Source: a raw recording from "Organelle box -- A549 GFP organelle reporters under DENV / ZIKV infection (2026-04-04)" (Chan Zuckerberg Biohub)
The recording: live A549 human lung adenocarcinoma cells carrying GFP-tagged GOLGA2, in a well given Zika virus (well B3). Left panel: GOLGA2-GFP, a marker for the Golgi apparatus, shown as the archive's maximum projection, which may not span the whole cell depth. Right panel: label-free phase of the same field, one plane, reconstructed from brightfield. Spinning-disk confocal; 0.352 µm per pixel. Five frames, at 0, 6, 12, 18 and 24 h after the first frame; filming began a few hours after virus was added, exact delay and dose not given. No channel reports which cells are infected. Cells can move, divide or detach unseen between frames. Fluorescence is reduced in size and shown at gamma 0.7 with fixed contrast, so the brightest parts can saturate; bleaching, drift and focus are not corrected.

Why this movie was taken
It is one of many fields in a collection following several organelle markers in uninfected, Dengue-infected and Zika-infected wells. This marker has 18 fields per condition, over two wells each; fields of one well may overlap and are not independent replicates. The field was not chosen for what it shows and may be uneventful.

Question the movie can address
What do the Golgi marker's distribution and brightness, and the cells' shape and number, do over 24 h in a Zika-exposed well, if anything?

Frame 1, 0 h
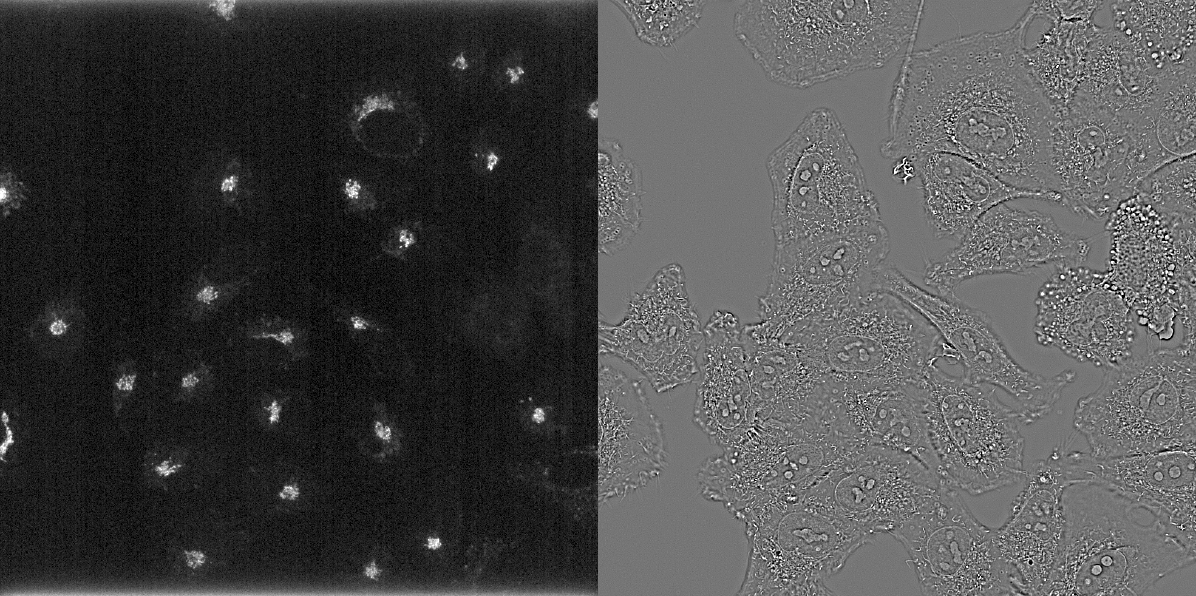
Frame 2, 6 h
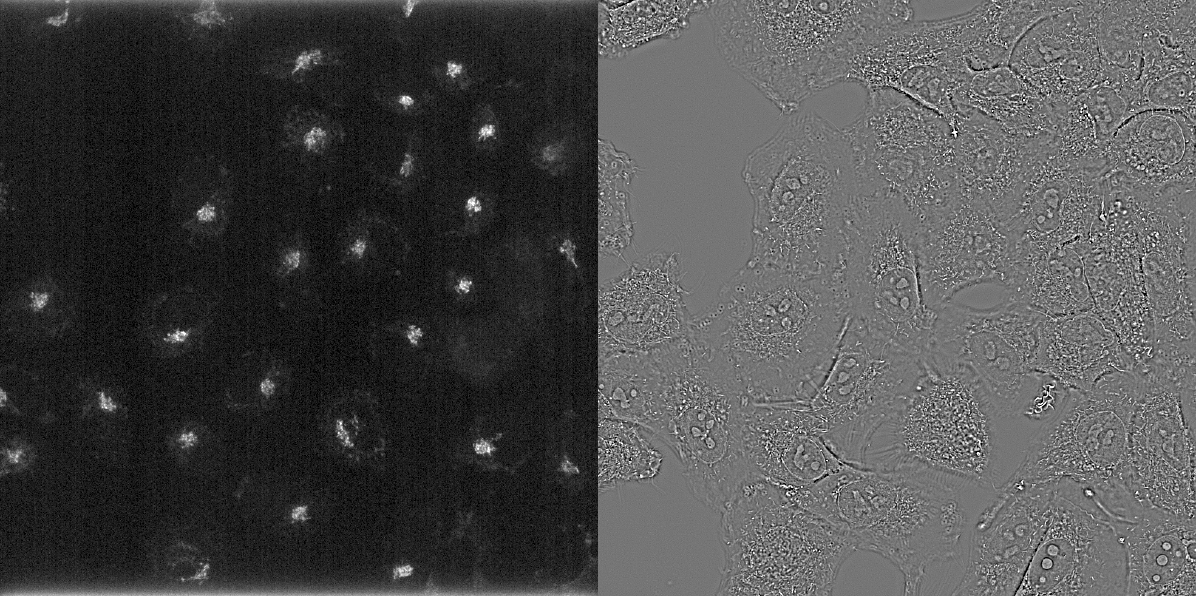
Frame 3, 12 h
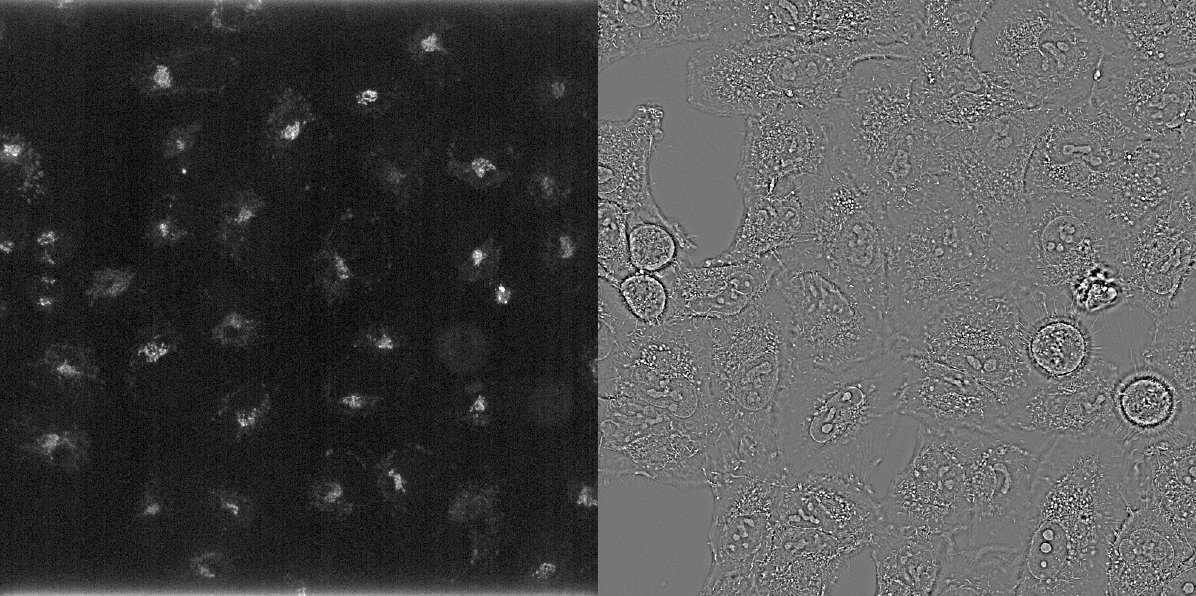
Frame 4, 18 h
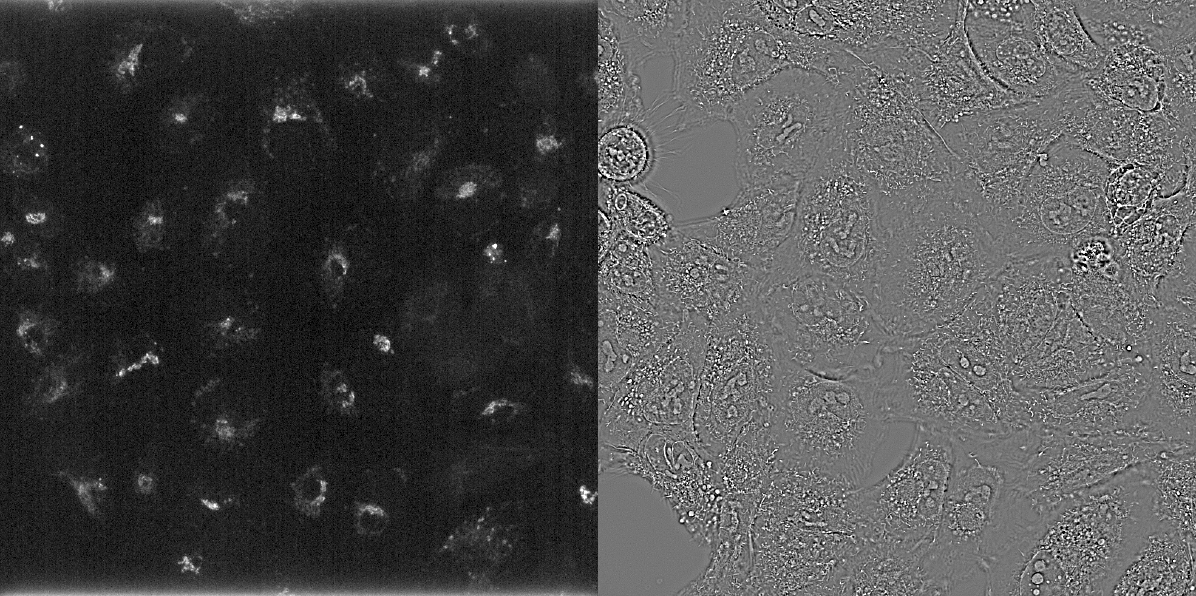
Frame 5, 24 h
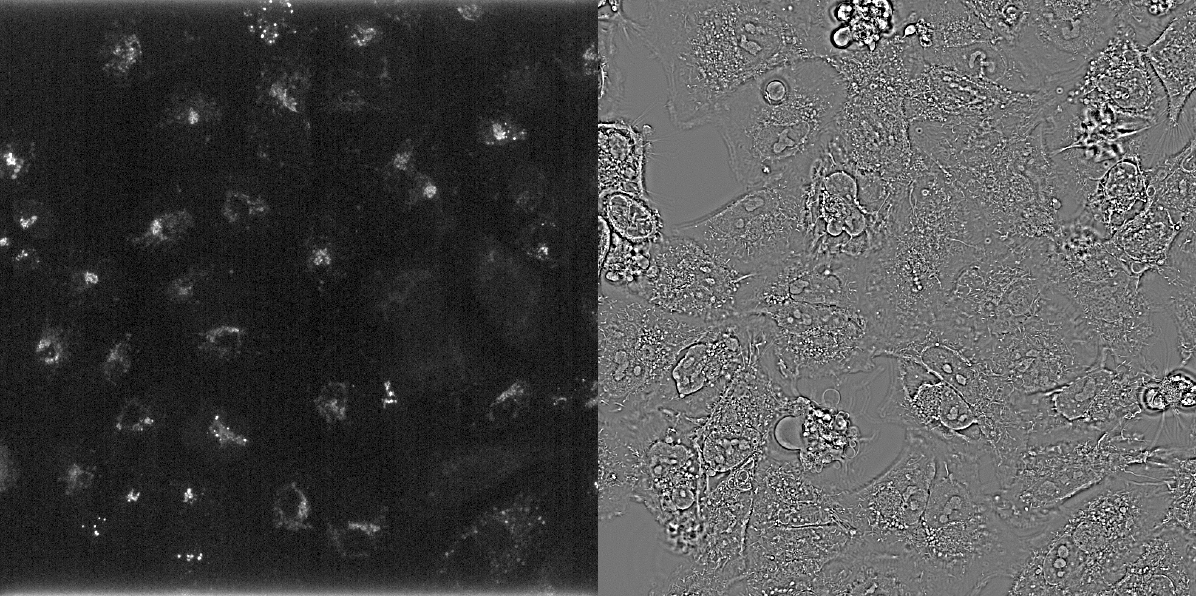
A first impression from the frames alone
The Golgi reshapes into hollow rings and arcs beside the nucleus, apparently beginning as early as 12 h. Seen: at 0-6 h most GOLGA2 clusters are solid. At 12 h at least one loosened Golgi has a dark centre, and by 18-24 h several cells have clear rings or arcs, some bordering a granule-rimmed zone in phase that lies beside the nucleus. Known: Zika factories in astrocytoma cells are juxtanuclear toroids with Golgi at core and surface (PMC8699624, cited in the notes). Inference: a growing compartment may be pushing the ribbon outward, so ring diameter would track infection stage. A hollow centrosomal region is an alternative, because one cluster already had a small dark centre at 0 h.

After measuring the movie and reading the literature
Golgi opens into rings in Zika-exposed wells
In two wells given Zika virus, 24 of 97 scored cells had the Golgi as a ring or arc at 18-24 hours of filming, against 0 of 73 in two virus-free wells, which fits the already described gathering of the Golgi around the virus's replication compartment, although nothing in this movie shows what fills the rings.

The decisive test, a stain for virus, ER and centrosome, cannot be made on this movie, and the Zika-Dengue comparison came out against a Zika-specific effect (16/55 against 3/17 late, p = 0.53). What follows is a firm change in Golgi shape with an inferred cause.

A549 cells normally hold the Golgi as a compact cluster beside the nucleus. In this field it starts that way, and by 18-24 h a minority of cells carry a ring or arc. In two label-hidden samples, clear rings or arcs made up 24 of 97 scorable Golgi in three Zika fields and 0 of 73 in two uninfected fields at 18-24 h; the main movie gave 7 of 31. Both Zika wells show it, but two wells per condition is the true sample. At 0 h a few hits exist in both (Zika 2/33, uninfected 2/20). The first reader's 12 h start is supported by one clear cell and a modest rise in an automatic score, 7/81 against 0/50.

Brightness is not the cause: uninfected Golgi dimmed to the Zika level stayed at 1/121. Chance is a partial cause for the automatic count, since randomly re-placed pieces reproduce about a third of it (25/336 against 36/168). The GFP picture is a maximum projection that may miss part of the depth. It can flatten a cup or tilted sheet into a ring or arc, and can fill a real hole, so shape and diameter are approximate. A projection alone should affect controls equally unless cell thickness differs, which I could not test.

Eleven of 16 late rings in the first sample are 6 µm or wider, too wide for a centrosome alone; the rest overlap normal small dark centres. The likeliest reading is that the Golgi has gathered around the viral replication compartment. The nearest paper that I opened, PMC8699624, shows this in fixed astrocytoma cells, with the same Golgi protein at the surface or core of a toroidal body beside the nucleus, and PMC13517270 repeats it. What remains new is the live course in A549 cells. The main rival is general Golgi stress: fragmented Golgi are about as common as rings late in the Zika wells, 24 of 123 sampled.

Parts of the first interpretation fail. Ring diameter does not follow time: of five cells followed by position, D narrows and E appears to close. The smooth interior in phase does not separate rings from compact Golgi (18/22 against 70/101, p = 0.30). Outward pushing of the ribbon is untested, since pieces may instead be gathered at a surface. The finding is a controlled live example of a rearrangement already in print.

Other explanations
1. General stress, swelling or fragmentation, with some pieces looking like rings (about 25%). For: Zika fragmentation is about as common as rings (24 of 123 sampled late; uninfected 2 of 77); the scatter null accounts for about a third of automatic hits; GM130 dispersal in Dengue and Zika infection is in print. Against: hits exceed that null, and cells B and E show continuous ridges around one cavity. No other stress was filmed as a control.
2. Normal hollow centre at the centrosome (about 5% for large rings; likely for small ones). For: small dark centres in uninfected wells, and five of 16 late hits are under 6 µm. Against: larger cavities exceed a centrosome (established knowledge). A centrosome could still be inside.
3. Golgi around the nucleus, mitosis or crowding (about 4%). For: the 0 h main-movie hit at x373,y104 (8.1 µm) is a perinuclear arc. Mitotic cells were not removed. Against: nucleoli lie outside named rings; the field with most Golgi, uninfected B4, has no late blind ring.
4. Imaging (about 1%). Dimming tested and rejected. Focus was not tested.

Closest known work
PMC8699624 (opened), nearest: fixed SNB19 astrocytoma cells; in Zika infection GM130 goes from one unit to a dispersed structure on the surface and/or core of a toroidal juxtanuclear viroplasm; Dengue slower (48 h). Caption of Figure 3g,g' indicates that it shows this. Same: protein, virus, place, rough timing. Differs: cell line, fixed, viral stain present. Left as new: a live, unstained A549 time course with uninfected controls.
PMC13517270 (opened): repeats the pattern with Zika and finds that NS3 alone makes a similar body with Golgi on its surface; caption of Figure 2D-F indicates it.
PMC8648732 (opened): GM130 expansion and dispersal in Dengue and Zika infection; no ring in the passages read.
PMC10754076 (opened): live ER clusters merging into a perinuclear compartment; no Golgi tracking in the passages found.
PMC8435300 (abstract only): Golgi barely visible by electron microscopy in Zika-infected glioblastoma cells.
Live Golgi rings in Zika-exposed A549 cells: not found in searches 14, 15, 26, 27, 28.

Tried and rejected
Absolute hollow score as a ring count: inflated by fragments and two bright speckled Dengue cells. First relative score: its peak window was too narrow (cell B at 18 h gave 1.55); redone with a wider window in a check. Smooth phase interior as proof: fails (p = 0.30). Steady growth: fails in D and E. Zika specificity: not shown (p = 0.53 against Dengue). Dimming as cause: rejected for uninfected Golgi dimmed to 62%. Small dark centres as an early stage: present in uninfected wells. Not done: the other 15 Zika and 16 uninfected fields, Dengue well B5, blind scoring at 12 h.

